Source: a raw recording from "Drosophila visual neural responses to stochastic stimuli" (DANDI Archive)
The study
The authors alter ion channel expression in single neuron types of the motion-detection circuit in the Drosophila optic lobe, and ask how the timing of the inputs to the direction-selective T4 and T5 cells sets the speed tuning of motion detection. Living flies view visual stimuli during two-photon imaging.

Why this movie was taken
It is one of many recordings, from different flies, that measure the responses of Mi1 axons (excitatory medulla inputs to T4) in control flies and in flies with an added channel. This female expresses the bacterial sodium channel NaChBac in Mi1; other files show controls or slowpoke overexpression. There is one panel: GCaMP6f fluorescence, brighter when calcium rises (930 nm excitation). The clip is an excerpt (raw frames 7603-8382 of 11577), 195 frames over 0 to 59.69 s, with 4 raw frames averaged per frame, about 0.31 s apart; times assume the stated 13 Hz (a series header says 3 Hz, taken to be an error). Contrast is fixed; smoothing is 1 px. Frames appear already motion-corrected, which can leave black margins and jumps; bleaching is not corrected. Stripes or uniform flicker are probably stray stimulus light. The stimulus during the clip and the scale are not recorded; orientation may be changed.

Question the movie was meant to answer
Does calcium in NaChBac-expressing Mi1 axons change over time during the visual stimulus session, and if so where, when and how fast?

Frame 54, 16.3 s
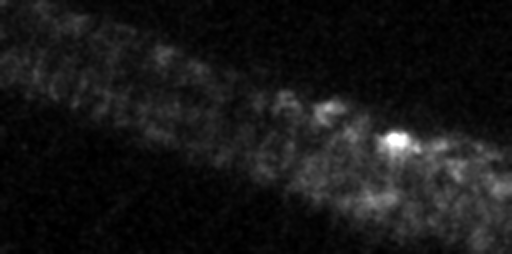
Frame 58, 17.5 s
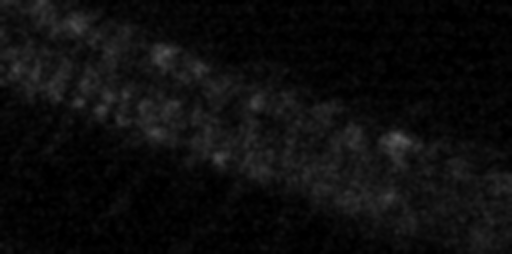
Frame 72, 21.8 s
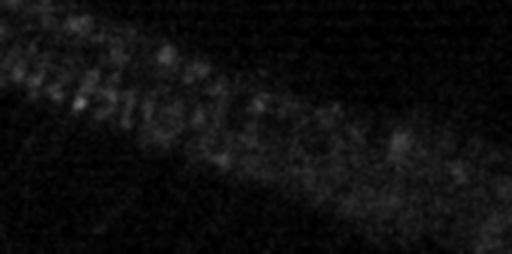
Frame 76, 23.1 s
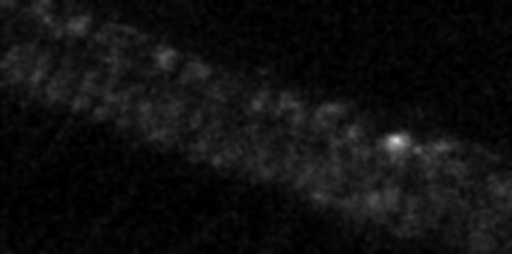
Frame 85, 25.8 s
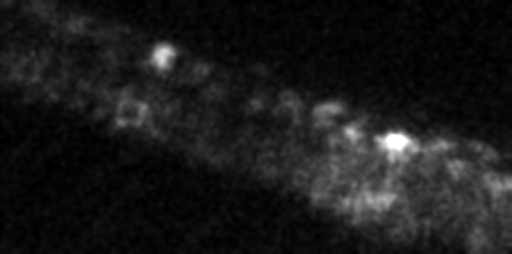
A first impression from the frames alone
A single far site holds calcium for about a second during a rest, then shuts off within one frame. Earlier notes record the site as barely visible at 20.3 s, intense from 20.6 s, at about three quarters at 21.5 s and mostly lost by 21.8 s, when a small residual spot remains. The near-end columns are silent at that time. A held level followed by a fast fall is not sensor decay. NaChBac inactivates slowly and can produce plateaus, so this is the clip's best candidate for a channel-driven plateau, seen in one cell rather than in the group response. A lasting input over one column, or a burst of repeated events blurred by frame averaging, would look the same.

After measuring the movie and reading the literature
One tiny spot holds calcium between visual responses
In one fly whose Mi1 visual neurons carry an added bacterial sodium channel, one tiny spot lit up once in a minute, for about 1.2 seconds, while the surrounding layer was quiet, and then faded no faster than other calcium signals in the movie; a similar spot appeared in one of two other flies with the channel, but what caused either is unknown.

What could not be tested comes first. The stimulus log, raw 13 Hz frames, full recordings, voltage and sufficiently bright controls are unavailable, so the cause of this event, its spontaneity and its dependence on NaChBac are all untested. The source paper could not be opened.

What is seen is one event. Mi1 neurons feed the motion-detecting T4 cells; in this fly the near half of their axon layer responds in epochs about ten seconds apart. In one gap a spot in the far half rises from 392 +/- 17 to 1923, stays at 1707, 1679 and 1461, then falls to 771 and 503. Nothing else there exceeds 521 in 60 s. Image motion and clipping do not explain it.

The first reader is half right. The hold is longer than sensor decay allows: with decay constants of 0.2-0.3 s, drive remains for four frames, about 1.2 s. The fall is ordinary, matching population offsets in the same movie. A plateau in one cell is not shown.

The event has the smallest footprint of seven responses measured, 164-243 pixels above a fixed level against 351-1514 in the other six; yet three of those six have cores as compact, with a second patch elsewhere. Arbor 8-20 pixels away lags in three of three rings, but not in the second fly. I withdraw my claim that a silent axon argues against a whole-cell event: axon tracks stay near noise in other events too.

One of five other movies has a similar event, so two of three NaChBac flies, no slowpoke fly (of one) and no control (of two) show it. The zeros are weak: injected copies were recovered in 5/30 and 0/30 control trials, 16/30 in slowpoke and 20/30 in the negative NaChBac fly. Long group responses occur in a control during stimulation, so duration alone does not point to the channel.

Timing also counts against a spontaneous origin. The strongest local event in five of five gaps fell 1.2-2.8 s before the next epoch, P = 0.09, and the second fly's event preceded its tissue rise by about 1.8 s. The site itself ignores every epoch.

The images are single planes, not projections, but averaging four raw frames could merge separate brief events, and the clip is 780 of 11577 raw frames, so no rate can be given.

NaChBac is known to prolong depolarisation in fly Kenyon cells (PMC12487611). What remains new is a description: compact, second-long calcium events in the Mi1 axon layer, one in each of two flies. A locally concentrated event is my preferred reading at about 45%.

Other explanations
1. Visual or stimulus-timed input to one column (about 20%, raised). For: timing before epochs, above; a column at the right fires at 0.0 and 40.0 s, both in gaps. Against: no response at this site in any epoch; timing P = 0.09. Missing test: stimulus record.
2. NaChBac plateau in a cell, partly out of plane (about 15%). For: hold of about 1.2 s; NaChBac gives depolarisations over 100 ms (PMC12487611); both events are in NaChBac flies. Against: 1 of 3 NaChBac flies shows none; shape differs between the two events; controls are too dim; stimulus-period group responses in control 183 have half-widths up to 8 frames, so a long hold alone does not need the channel. Missing test: voltage, or bright controls.
3. Several brief events merged by 4-frame averaging (about 8% as separate from the others, but compatible with all of them). For: a 0.31 s frame cannot separate them. Missing test: raw 13 Hz frames.
4. Glia or a stressed or damaged neurite (about 10%). For: isolated, compact, second-scale; larval astrocyte transients have FWHM 1.7-5.5 s (PMC7721441). Against: needs off-target expression, not shown.
5. Motion, focus or display artefact (about 2%). Against: checks.

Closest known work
Nearest: PMC12487611 (opened, passages), NaChBac in Drosophila Kenyon cells, 5/7 cells with prolonged (>100 ms) transient depolarisations, none in controls. Same: fly neurons, same channel, prolonged events. Differs: whole-cell recording under current steps, another cell type, reduced excitability overall. Left as new: only the description of a compact calcium event of about 1.2 s in the Mi1 axon layer, 1 event in each of 2 flies, cause unknown.
PMC7721441 (opened, passages): spontaneous microdomain transients in larval fly astrocytes. Same: isolated, compact, second-scale. Differs: glia, larva.
PMC11452489 (opened, passages): plateau depolarisations behind large calcium transients in cultured neurons. Differs: shorter events, cultured cells, simultaneous electrical recording.
PMC6079023 (opened, passages): Mi1 calcium during optogenetic L1 activation. Same cell type; evoked fall in calcium.
PMC6664352 (in search results, a check, not opened): review of compartment calcium signals.

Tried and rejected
Dark-axon argument: withdrawn, test insensitive. Stimulus-timing test: lags 1.23, 1.23, 2.15, 1.85, 2.77 s, P = 0.09; neither established nor excluded, and gap limits were set by hand. Lag comparison with 4 evoked events is biased, because distant pixels were picked for responding; the lag rests on the in-step prediction for one event. First focal scan failed its own positive control and is not used; a check recovers frame 68 (Z 69.9). Before its final filters a check gave 35 candidates in this movie and 15 in control 233, but only frame 68 met duration of at least 4 frames. A check 'local' hits in controls were mostly single frames, some at image margins, taken as motion. An earlier injection test with another detector gave 9/12, 12/12, 11/12, 9/12 and, for controls 233 and 183, 1/12 and 0/12; a check replaces it. Not possible: raw 13 Hz frames, stimulus log, full recording.

